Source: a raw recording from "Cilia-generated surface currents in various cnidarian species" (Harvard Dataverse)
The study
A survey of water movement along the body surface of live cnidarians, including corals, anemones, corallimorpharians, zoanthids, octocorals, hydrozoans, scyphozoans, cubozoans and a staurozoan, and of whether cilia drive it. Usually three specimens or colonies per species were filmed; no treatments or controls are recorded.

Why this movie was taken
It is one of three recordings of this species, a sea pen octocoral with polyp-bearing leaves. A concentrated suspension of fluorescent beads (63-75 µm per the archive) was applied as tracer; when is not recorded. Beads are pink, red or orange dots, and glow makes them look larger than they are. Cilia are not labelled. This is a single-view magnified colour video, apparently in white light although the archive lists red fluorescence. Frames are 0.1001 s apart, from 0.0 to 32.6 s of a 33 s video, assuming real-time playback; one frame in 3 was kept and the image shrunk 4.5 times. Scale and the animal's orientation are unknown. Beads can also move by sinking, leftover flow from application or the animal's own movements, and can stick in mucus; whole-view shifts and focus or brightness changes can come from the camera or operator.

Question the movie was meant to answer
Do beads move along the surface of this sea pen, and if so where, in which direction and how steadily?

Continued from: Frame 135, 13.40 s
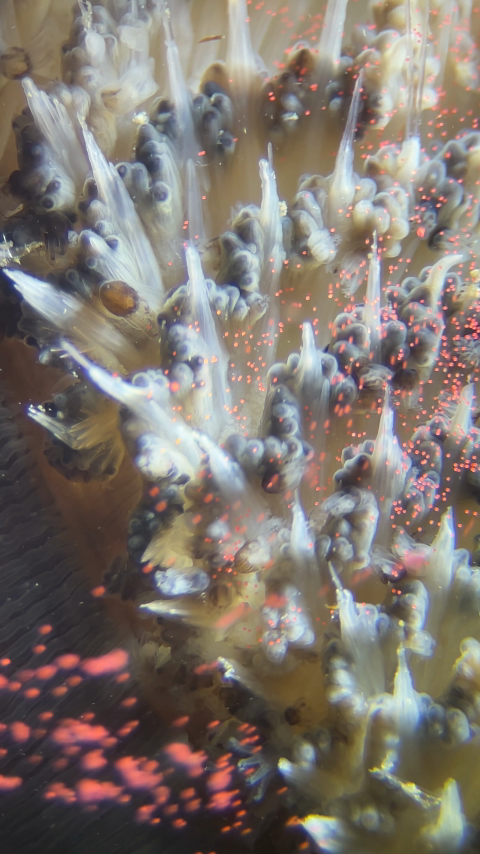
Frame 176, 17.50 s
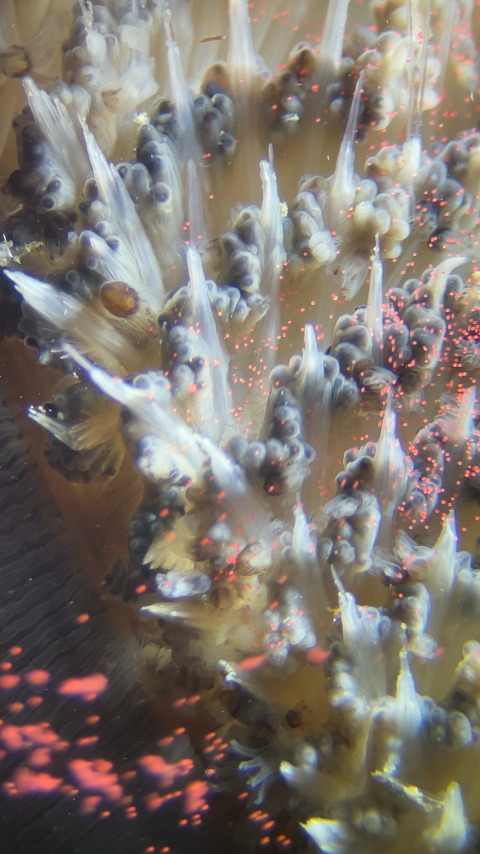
The water over the colony no longer simply runs down. The large blurred clump above the dark sheet slows its drift away from the leaves over the first second or two, then turns to run more nearly parallel to the sheet's border. An isolated bead closer to the upper leaf margin takes a similar course at an almost steady, perhaps slightly rising, speed, while specks on the sheet stay almost fixed.

Over the middle leaves, a coherent stream still crosses the polyp clusters away from the sheet. It holds its speed, but its heading swings steadily toward the side from which the pipette had entered, passing over polyps and gaps alike. Such a smooth turn, shared by beads over different tissues, fits a broad circulation better than ciliary tracts. Sinking could add to the shared component, and weak polyp or siphonozooid pumping remains possible.

Many other compact beads stay with the tissue beneath this stream, including the pair on the dark, tentacled polyp and several on its neighbour's tentacles. They are probably stuck or settled; no tentacle visibly bends to take them in. Beads continue past the polyp at the sheet's edge, whose tentacles stay spread, and the rounded polyps remain closed.

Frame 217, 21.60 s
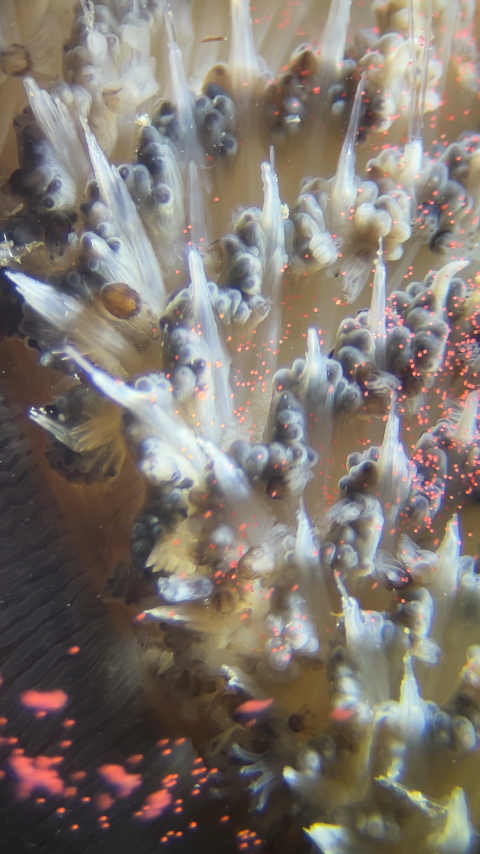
The water above the colony now drifts at a slow, fairly steady rate, about 16 s after the applicator left. An isolated bead over the dark sheet advances by almost the same distance in each part of the interval, as does another passing a pale spine tip at the leaf margin without being caught. Over the middle leaves the aligned stream persists, slowing only slightly as its heading swings further toward the side the pipette came from. Jet momentum alone should fade faster, so another driver, such as thermal or surface-driven circulation, sinking, or weak pumping or ciliary flow from the colony, may contribute.

The drift fans out. Beads near the margin run along it, blurred clumps above the leaves veer inward, and the large clump over the sheet again heads mainly away from the leaves, so its earlier turn did not last. Many of these beads probably ride above the epithelium.

Among the far polyps most beads stay with the tissue. Leaves and spines shift slightly, more on the side away from the upper sheet, which could be slow leaf movement or a change of view. One polyp hanging below a pale cluster shows more of its tentacle bundle than before, perhaps extending; the rounded polyps remain closed and the tentacles at the sheet's edge stay spread.

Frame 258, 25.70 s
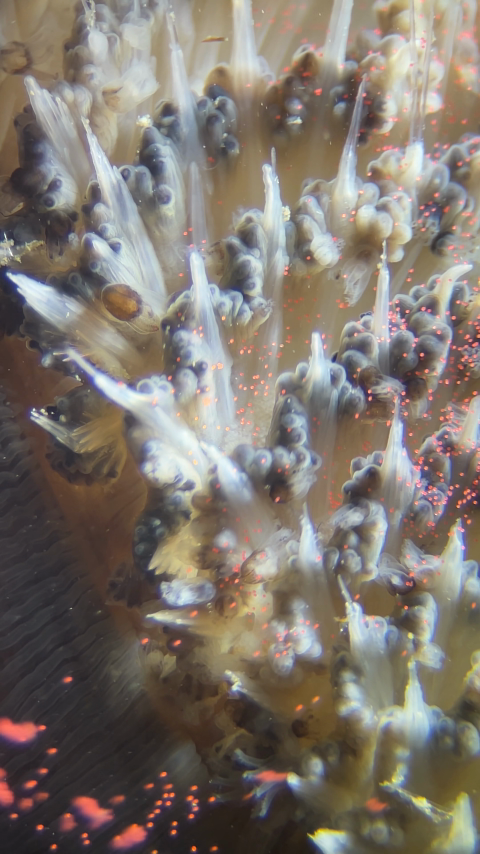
Water above the leaf margin keeps drifting at an almost constant pace. The isolated bead over the dark sheet, two beads leaving the pale spine at the leaf margin, and another crossing a pale structure and that spine all run along the margin at similar speeds, and none sticks. Such matched motion over different tissues points to a broad current or sinking more than to local ciliary tracts, although a weak drive by the colony remains possible. Over the middle leaves, by contrast, the aligned stream slows by about a quarter and carries fewer beads. The large clump over the sheet moves faster, and late in the interval its path bends more directly away from the leaves, so not everything follows one uniform drift.

Most beads among the far polyps stay with the tissue, as do those resting on tentacled polyps between the leaves. A blurred clump nears the tentacles at the sheet's edge, which neither curl nor visibly capture it, and the rounded polyps stay closed. The polyp below the pale cluster continues to show a longer tentacle bundle.

Leaves and spines shift outward a little faster, progressively more toward the tentacled polyp and the leaf margins beyond it. The shift is uneven, so a simple magnification change does not explain it fully; slow hydraulic expansion could, but so could tilt or parallax, so I can't claim inflation.

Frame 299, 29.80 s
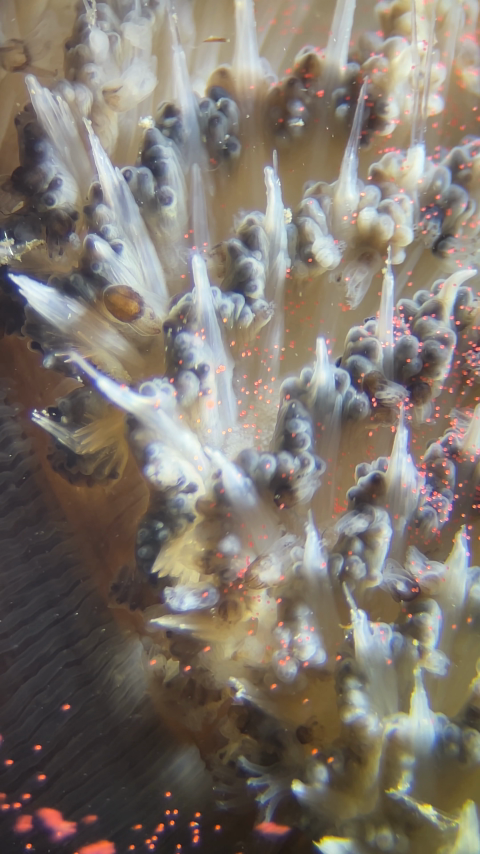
The drift over the colony is weakening. The isolated bead over the dark sheet slows slightly, and over the middle leaves the once-broad stream dwindles to a few beads moving at roughly half the pace they had at 21-22 s. Beads near the leaf margin run roughly parallel to it while edging toward the leaves, and large blurred clumps over the sheet leave faster and more directly away from the leaves. Different speeds and headings fit sheared or layered circulation, perhaps with sinking, better than one ciliary stream along the epithelium.

A blurred clump passes the tentacles at the sheet's edge, which neither curl nor hold it. Nearly all beads among the far polyps travel only with the tissue, and the few resting on tentacled polyps between the leaves remain there. The rounded polyps stay closed.

Spines continue the gradual, one-way shift, somewhat faster than before and greatest in the leaves farther from the upper sheet. At the border, a spine tip moves somewhat more than some specks on the sheet, which modestly favours slow leaf movement or hydraulic expansion, though camera tilt or parallax remains possible. This shift also contributes to nearby beads' apparent speed.

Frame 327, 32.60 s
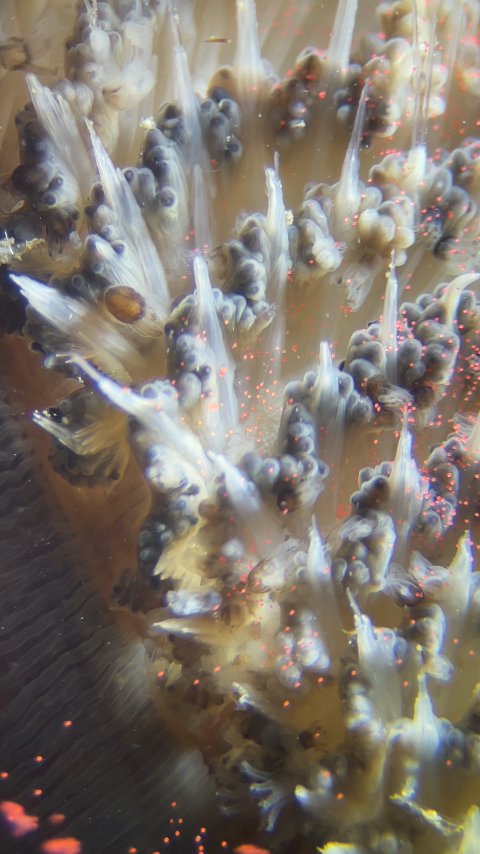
The colony ends the recording calm, with most polyps closed and water drifting ever more slowly above it. The isolated bead over the sheet has lost about a quarter of its 25 s speed, and only a few beads still move over the middle leaves. In-focus beads near the leaf margins, including one crossing a spine's face, advance smoothly along the margin and edge toward the leaves without sticking. Blurred clumps over the dark sheet instead head mainly away from the leaves. These differing headings still fit layered circulation, perhaps with sinking; a weak drive by the colony's cilia or siphonozooids remains possible.

One bead comes to overlie a dark, apparently tentacled knob between the leaves, but it keeps drifting. Elsewhere two beads still rest on a dark, tentacled polyp, where they have stayed since about 13 s, and others rest on its neighbour's tentacles: retention, but with no visible tentacle movement to show active capture. The polyp below the pale cluster ends with a clearly longer bundle of tentacles exposed than at the start, perhaps slow extension or a change of viewing angle. Leaves continue their uneven outward shift, leaving expansion and camera change unresolved.

Overall, beads move above this sea pen in streams that change heading together, but this movie shows no convincing coherent ciliary transport along its surface.

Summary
This sea pen's leaves carry polyps between stiff spines, probably bundles of sclerites. Most polyps appear contracted throughout, but one beside the dark sheet and several among the leaves have tentacles out from the start. The applicator arrives by 2.7 s and expels repeated bead pulses from about 2.9 to 4.9 s. The jets cross several polyp clusters within tenths of a second, split and slow among the spines, and leave the closed surfaces nearly bead-free. No polyp visibly withdraws. After the tool leaves at 5.2 s, the drift above the sheet slows until about 15-16 s, then continues slowly. Over the middle leaves a coherent stream first follows the jet's line (6.6-9 s), then crosses the leaves away from the sheet (11-14 s) and turns back toward the side the pipette came from (17-28 s) while fading. Many other beads settle and move only with the tissue, including a few on expanded polyps. Leaves shift outward unevenly, by a few percent, faster late in the movie; slow expansion and camera change remain unresolved.

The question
Partly answered. Beads clearly move over this sea pen, coherently, but this movie does not show convincing transport along its surface by the animal. Motion at 2.9-5.2 s follows the pipette and is jet-driven. Afterwards, beads over the sheet head mainly away from the leaves, while those over the middle leaves form an aligned stream whose heading turns smoothly by roughly 140 degrees. From 11 to 20 s this stream is steady in speed, then it fades to a few beads by 30 s. Beads along the leaf margin drift slowly and nearly steadily until about 25 s, then slow. A stream that turns as a whole over unchanged tissue fits recirculating water better than fixed ciliary tracts, and many of its beads are blurred and probably above the epithelium. Sinking probably contributes to settling; a weak ciliary or siphonozooid contribution cannot be excluded.

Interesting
First, beads stay among the far polyps, in gaps between leaves and on a few tentacled polyps while others stream past (from about 7 s to the end); two rest on one dark, tentacled polyp from about 13 s. Sheltered water, settling, mucus adhesion or the start of capture could do this. I am confident of the retention, but not its cause, because no tentacle visibly moves. Dye, side-view tracking, mucus staining and gentle rinsing could separate these.

Second, polyps show no visible withdrawal during or after the jets, even those with tentacles already out. They may be unresponsive to this stimulus. I am moderately confident, since the tool and beads hid some polyps. Calibrated jets on expanded and contracted colonies, with touch as a comparison, would test this.

Third, leaves spread by a few percent by 32.6 s, accelerating and unevenly, and one polyp's tentacle bundle looks longer from about 17 s on. Slow hydraulic inflation and polyp extension could do both, but confidence is low because tilt, parallax or focus change could too. A fixed camera, a scale beside the colony and simultaneous tracking of siphonozooid flow would help.

